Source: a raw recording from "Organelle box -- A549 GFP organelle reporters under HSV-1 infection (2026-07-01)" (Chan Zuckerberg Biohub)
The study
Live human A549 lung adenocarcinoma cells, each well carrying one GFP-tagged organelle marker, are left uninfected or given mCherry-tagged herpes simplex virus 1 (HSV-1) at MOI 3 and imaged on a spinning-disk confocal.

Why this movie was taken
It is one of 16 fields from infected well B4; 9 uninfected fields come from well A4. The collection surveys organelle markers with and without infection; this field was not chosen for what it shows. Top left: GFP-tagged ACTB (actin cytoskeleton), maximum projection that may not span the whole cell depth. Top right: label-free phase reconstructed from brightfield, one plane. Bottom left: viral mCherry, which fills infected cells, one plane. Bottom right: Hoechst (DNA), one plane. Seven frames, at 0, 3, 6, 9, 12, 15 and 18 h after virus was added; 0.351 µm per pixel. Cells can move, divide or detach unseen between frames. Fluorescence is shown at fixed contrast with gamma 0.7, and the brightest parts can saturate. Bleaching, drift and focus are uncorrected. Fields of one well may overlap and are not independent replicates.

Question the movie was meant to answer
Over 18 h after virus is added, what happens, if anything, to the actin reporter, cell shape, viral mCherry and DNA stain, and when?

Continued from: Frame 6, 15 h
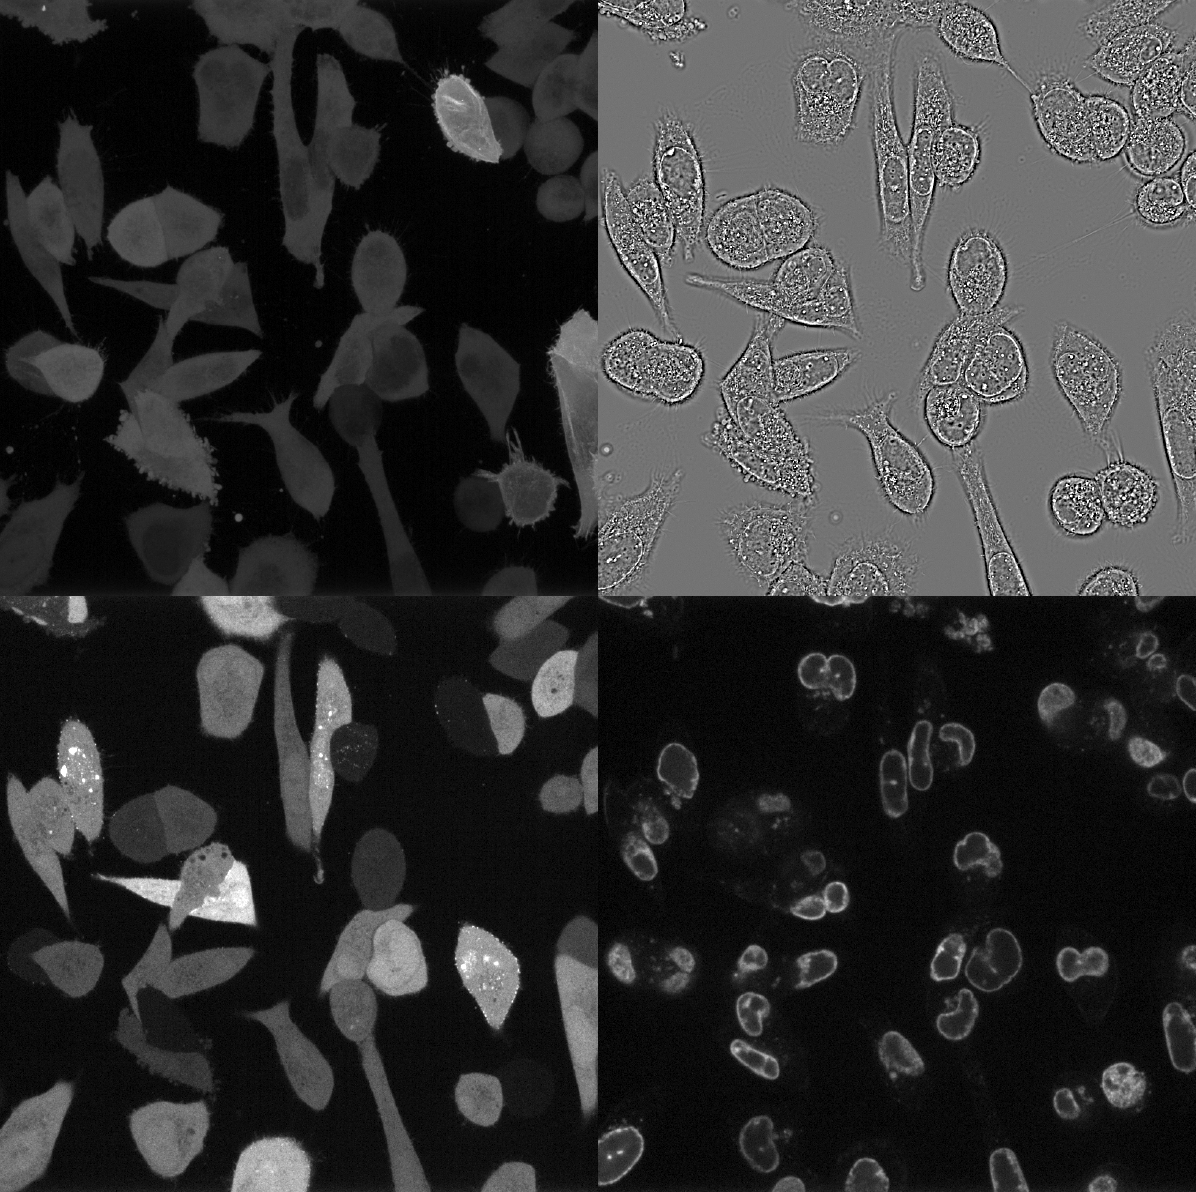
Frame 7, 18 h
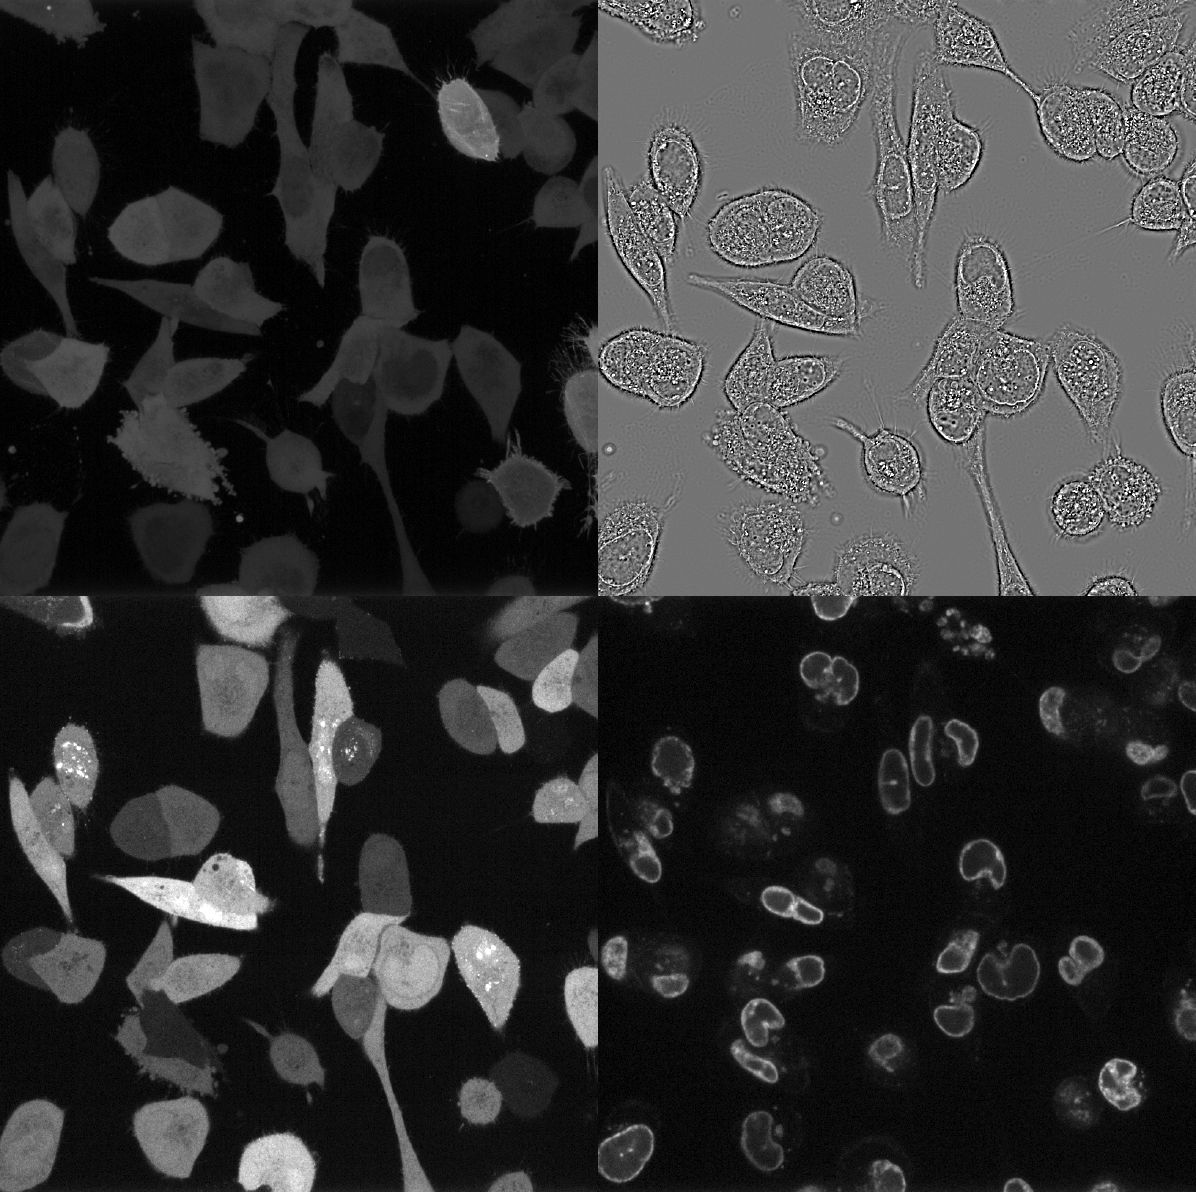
By 18 h the infection is late but shows no sign of lysis: every cell followed here retains its mCherry, so membranes are probably intact. The earliest expressers level off, with the first infected cell, its neighbour and the left-hand cell nearly unchanged since 15 h, while later ones keep climbing. The brightest GFP-ACTB cell becomes strongly mCherry-positive, with fewer actin streaks and fine spikes at one end. The lower-right spiky cell roughly doubles its still faint mCherry as its textured chromatin breaks into clumps and a rim around dark spaces, supporting late infection there.

Shape changes run both ways. The teardrop cell below centre and the long right-edge cell round up, leaving spikes or retraction fibres, and the cell against the wedge-shaped expresser draws back into a rounder form. A central expresser instead spreads to meet the right-hand expresser, its nucleus outlined within mCherry-filled cytoplasm. In the C-shaped-nucleus cell, puncta gather near the nuclear indentation, perhaps by vesicle transport toward the centrosome.

Overall, retraction precedes most detectable expression; mCherry and Hoechst rims spread from 9 h. GFP-ACTB is remodelled and persists, but has dimmed by about 40% since 0 h, against under 10% in uninfected fields. Those fields never show the retraction or the rims, so both go with exposure to virus.

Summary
A549 cells use cortical actin, protrusions and adhesions to stay spread while incoming HSV-1 takes over their nuclei. At 0 h they form broad, connected islands with textured nuclei and no detectable mCherry. At 3 h, one rounding cell is faintly positive. By 6 h, cells across the field have separated and narrowed, leaving actin-containing retraction fibres, although only about half a dozen clearly express mCherry. Cell cover falls from about 76% at 0 h to 49% at 6 h and 40% at 9 h, then holds; uninfected fields instead grow to near confluence.

Expression becomes widespread at 9 h, reaches most cells by 12 h and is nearly field-wide by 15–18 h. Hoechst increasingly forms rims around dim interiors, consistent with viral replication compartments displacing chromatin. Nuclear number stays near 35, whereas the uninfected fields gain nuclei and show mitoses, so proliferation has probably stalled.

GFP-ACTB moves with the changing cortex and persists, but dims by about 40%, far more than in uninfected fields (under 10%). Bleaching alone cannot explain this; reduced host expression or changed cell geometry could. Some cells respread while others round as late as 18 h. The followed cells retain mCherry, arguing against widespread membrane rupture, but unseen detachment cannot be excluded.

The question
The movie answers the timing well: retraction begins by 3 h and is field-wide by 6 h; mCherry starts faintly at 3 h, spreads at 9 h and by 18 h levels off in the earliest cells while later ones still climb. Hoechst rims appear at 3–6 h in the first expresser and predominate from 12 h. GFP-ACTB is rearranged from spiked island margins into retraction fibres, blebs and mostly smooth cortices, without wholesale loss.

The uninfected fields settle part of the cause. Two checked ones show no retraction, mCherry or rims, while two other infected fields retract by 6–9 h and form rims, so these changes go with virus exposure rather than general culture or imaging stress. Overall Hoechst dimming, about half by 18 h, occurs in both wells and is not viral evidence. One well per condition, three-hour sampling and single-plane Hoechst still limit onset and mechanism.

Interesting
1. Retraction precedes most mCherry, then partly reverses: the central round cell later spreads, and the one beside the wedge-shaped expresser flattens at 15 h before rounding again by 18 h. This may separate an entry or early-gene response from later infection. The sequence is fairly certain and virus-associated; which viral step drives it is not. Compare mock inoculum, UV-inactivated and replication-blocked virus with frequent imaging.

2. Several cells with bright GFP-ACTB and spiky or knobbly margins express late, including the brightest cell and the lower-right spiky cell. High actin or a contractile state might delay infection, or these cells may have received less virus. Confidence is low: across three infected fields, GFP level barely predicts mCherry at 12 h (rank correlations −0.03 to −0.19, none significant), although the brightest quarter had lower median mCherry in each. Track onset against initial GFP across all fields.

3. The central round expresser's nuclear section grows from about 160 µm² at 9 h to 350–390 µm² at 15–18 h. Part of this is respreading, because it was already about 240 µm² before the cell rounded, but it ends clearly above that. In Vero cells, HSV-1 nuclei keep their volume to 8 h and enlarge by 12–16 h (PMC6832731), so expanding replication compartments are plausible here. Confidence is good for area and low for volume. Measure three-dimensional nuclear volume with an ICP8 label, with and without viral DNA polymerase inhibition.

